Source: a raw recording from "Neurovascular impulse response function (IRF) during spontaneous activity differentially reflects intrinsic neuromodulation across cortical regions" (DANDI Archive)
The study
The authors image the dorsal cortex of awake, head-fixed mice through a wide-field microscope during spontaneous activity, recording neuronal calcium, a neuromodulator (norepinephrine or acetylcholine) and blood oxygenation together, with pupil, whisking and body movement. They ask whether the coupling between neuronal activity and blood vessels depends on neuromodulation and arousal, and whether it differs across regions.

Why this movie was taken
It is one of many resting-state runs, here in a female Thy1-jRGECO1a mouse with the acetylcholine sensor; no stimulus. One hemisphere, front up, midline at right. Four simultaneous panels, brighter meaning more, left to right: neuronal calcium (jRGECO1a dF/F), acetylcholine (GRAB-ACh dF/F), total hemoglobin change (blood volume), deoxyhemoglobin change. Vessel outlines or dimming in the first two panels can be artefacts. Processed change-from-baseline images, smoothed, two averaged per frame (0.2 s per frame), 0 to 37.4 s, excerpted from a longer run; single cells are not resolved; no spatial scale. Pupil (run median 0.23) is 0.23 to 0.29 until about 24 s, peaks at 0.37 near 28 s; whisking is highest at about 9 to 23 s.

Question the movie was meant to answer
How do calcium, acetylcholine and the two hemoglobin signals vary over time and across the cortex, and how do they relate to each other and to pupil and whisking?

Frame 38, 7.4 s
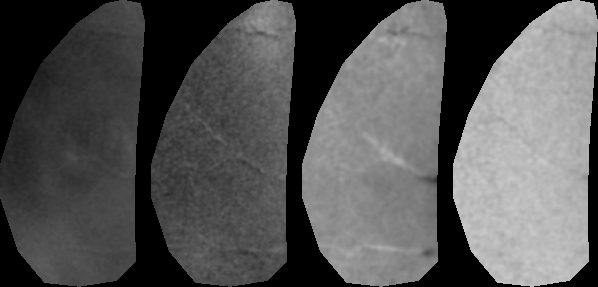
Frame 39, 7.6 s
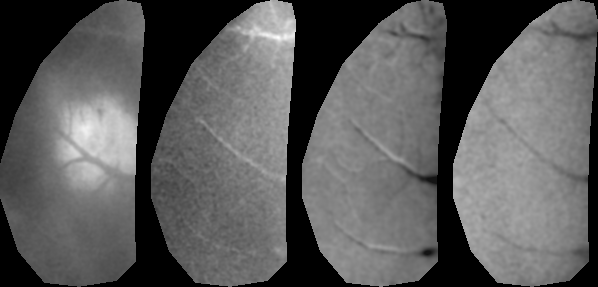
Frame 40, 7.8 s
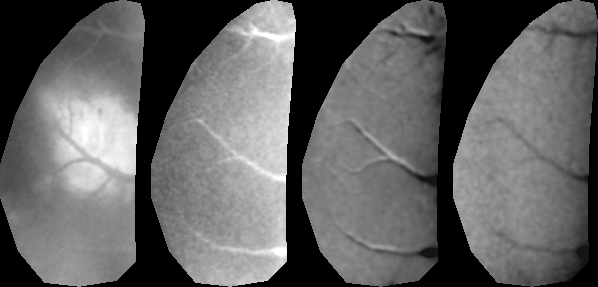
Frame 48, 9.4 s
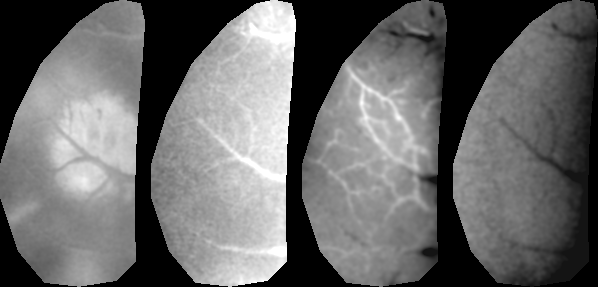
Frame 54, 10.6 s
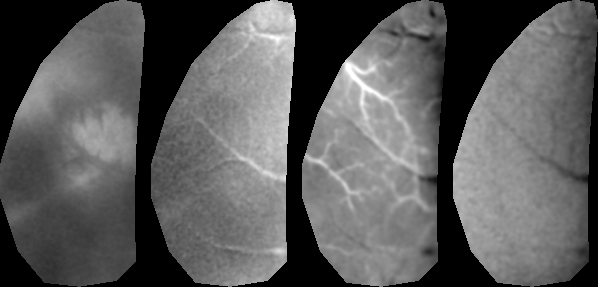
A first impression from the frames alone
Deoxyhemoglobin drops in tissue and veins with the first burst, too early for that burst to have caused it, whereas veins lag in the fourth. Seen: deoxyhemoglobin is already falling at 7.4 s. At 7.6 s, when calcium first jumps, the whole hemisphere and the oblique vein are lower together, and pial loops are only clear at about 8.4 s. In the fourth burst tissue deoxyhemoglobin falls first, the oblique vein is still brighter than tissue at 35.8 s, and it clears only by 36.2 to 36.4 s. Established: oxygen-rich blood must cross capillaries before reaching veins, so a vein should lag tissue. Inference: inflow had probably risen before the first burst through a shared autonomic or movement-linked drive, while the fourth burst shows the normal transit delay. Movement or spectral unmixing error could imitate the first pattern.

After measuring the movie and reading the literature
Blood oxygenation swings up before a brain burst
In one awake mouse, blood in the imaged half of the cortex became richer in oxygen in the second before one of four bursts of nerve-cell activity, perhaps as part of a slow rhythm already under way; whether the veins then behaved differently from a later burst cannot be judged, because the vein pixels were saturated at that moment.

The central comparison cannot be made. Vein pixels were clipped at display white, up to 81% in the oblique vein, just before the first burst, and too few clean frames remain to fit a vein delay there. The claim that veins fall with tissue in the first burst but lag in the fourth is therefore untested in its first half. The second half is supported: in the fourth burst veins trail tissue by 0.20-0.27 s at half fall, or 0.08-0.10 s when fitted on unclipped frames, against 0.04 s in a burst-free cycle. These fitted delays are shorter than one frame.

What is seen is an early fall. In 1 of 4 bursts, tissue deoxyhemoglobin dropped strongly (3.18 uM) in the second before onset. It occurred in lateral tissue too, with rising blood volume. A small calcium and acetylcholine rise at 7.2 s accompanies its end. In five other movies, 1 of 16 detected calcium onsets had a fall in the lowest tenth beforehand, in a file with uncertain labels and with calcium already rising for part of it. This is not a regular precursor of bursts.

The cause is inferred. A similar burst-free fall came one cycle earlier, and total hemoglobin led deoxyhemoglobin by about half a second. Across six movies, 17 of 32 large deoxyhemoglobin falls came with little calcium. A calcium filter fitted without this epoch predicted almost none of the drop. These favour an ongoing whole-cortex swing. Against it, there are only two cycles, a sinusoid missed the timing, the filter cross-validates at 0.64 rather than the training 0.83, and in two movies falls did accompany calcium rises. A shared arousal drive or a high-gain response to small events near 6 s remains open.

Processing matters. Averaging two frames blurs delays below 0.2 s; display scaling produced the clipping; the excerpt holds four bursts and begins only 7.6 s before the first, so the rhythm's history is unseen. None of these would create a 3 uM fall over five frames. The sudden drop at 7.6 s is different: zero lag to calcium, midline-graded, with falling volume in veins. Movement or unmixing is likely but unproven.

The nearest paper opened, PMC4922613, already reports global hemodynamic fluctuations tied to arousal. What remains is one multi-signal example, not a new phenomenon.

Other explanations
1) Shared arousal, autonomic or movement drive reaching vessels before neurons (the reader's inference), about 25%. For: fall steeper and earlier than the extrapolated rhythm; calcium and acetylcholine rise slightly at 7.2 s; in rec_16124007 adding calcium from after the blood change raises cross-validated R2 from 0.40 to 0.63. Against: that gain is absent or slight in the others (0.64 to 0.62 here, 0.28 to 0.29, -0.21 to -0.13, 0.30 to 0.28, 0.32 to 0.19); 1 of 4 bursts here and 1 of 16 onsets elsewhere. Flow, pressure and respiration tests cannot be run.
2) High-gain response to small calcium/acetylcholine events at 5.8-6.2 s (similar event at 3.2 s before the earlier fall), about 20%. For: calcium to -HbR correlation 0.61 at 1 s in the quiet period; events visible. Against: a linear filter predicts almost no fall, but a nonlinear response was not tested.
3) Breathing-driven arterial oxygen (PMC6893036): not testable; total Hb also rises, so not the sole cause. Counted within the main explanation.
4) Motion or unmixing: about 5% for the smooth 6.4-7.4 s fall, about 70% for much of the step at frame 39; unproven, as the motion proxy was weak.

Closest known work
Nearest: PMC4922613 (opened, passages read): awake mouse visual cortex has large field-wide hemodynamic fluctuations, correlated with pupil at delays of -0.5 to +0.5 s, with a common cause proposed. Same: global swings not simply following local activity. Left as new: one example with calcium, acetylcholine and HbR recorded together in which the swing precedes a burst.
PMC6893036 (opened, passages): locomotion raises oxygenation even with vasodilation blocked, and respiration rate correlates with oxygenation. Differs: locomotion, no bursts.
PMC12361817 (opened, passages): intermittent 0.05-0.25 Hz vasomotion/flowmotion in awake mice, artery-to-vein delay 0.33 +/- 0.58 s. Same: slow rhythm, short downstream delay. Differs: flow, not HbR; it says vasomotion typically lacks network-wide synchrony, which counts against purely local vasomotion here; this clip's 0.27 Hz is just above its band.
PMC11209646 (opened, passages): global voltage and hemodynamics correlate with pupil near zero lag; fast global hemodynamic transients treated as noise. Differs: no vein timing.
PMC11177117 (opened, passages): similar microscope; the Fig. 2b caption indicates spontaneous calcium, acetylcholine and hemoglobin traces. Figure not visible here.

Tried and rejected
Vein lag for burst 1 on unclipped frames: not possible, 3 frames. Motion proxy from vessel edges: too noisy; its step size correlates only 0.12 with HbR step size and its largest jumps are at other frames. Calcium crosstalk as the source of the frame-39 step: HbR change does not follow the calcium map (r 0.15), although the next step does in part (r -0.49, frames 39 to 40). Circular-shift test of calcium rise during HbR falls: 21st to 100th percentile across movies, with 2 of 6 at the 100th, i.e. falls there do accompany calcium, against my reading. Sinusoid extrapolation failed on timing. Adding acetylcholine to calcium raised cross-validated R2 in 5 of 5 other movies (0.28 to 0.36, -0.21 to 0.00, 0.40 to 0.50, 0.30 to 0.52, 0.32 to 0.51) but not here (0.64 to 0.61); acetylcholine panels can carry hemoglobin artefact, so this is not read as biology. The onset detector found three of the four bursts here and missed the fourth. A literature search for anticipatory hemodynamics gave no direct match.

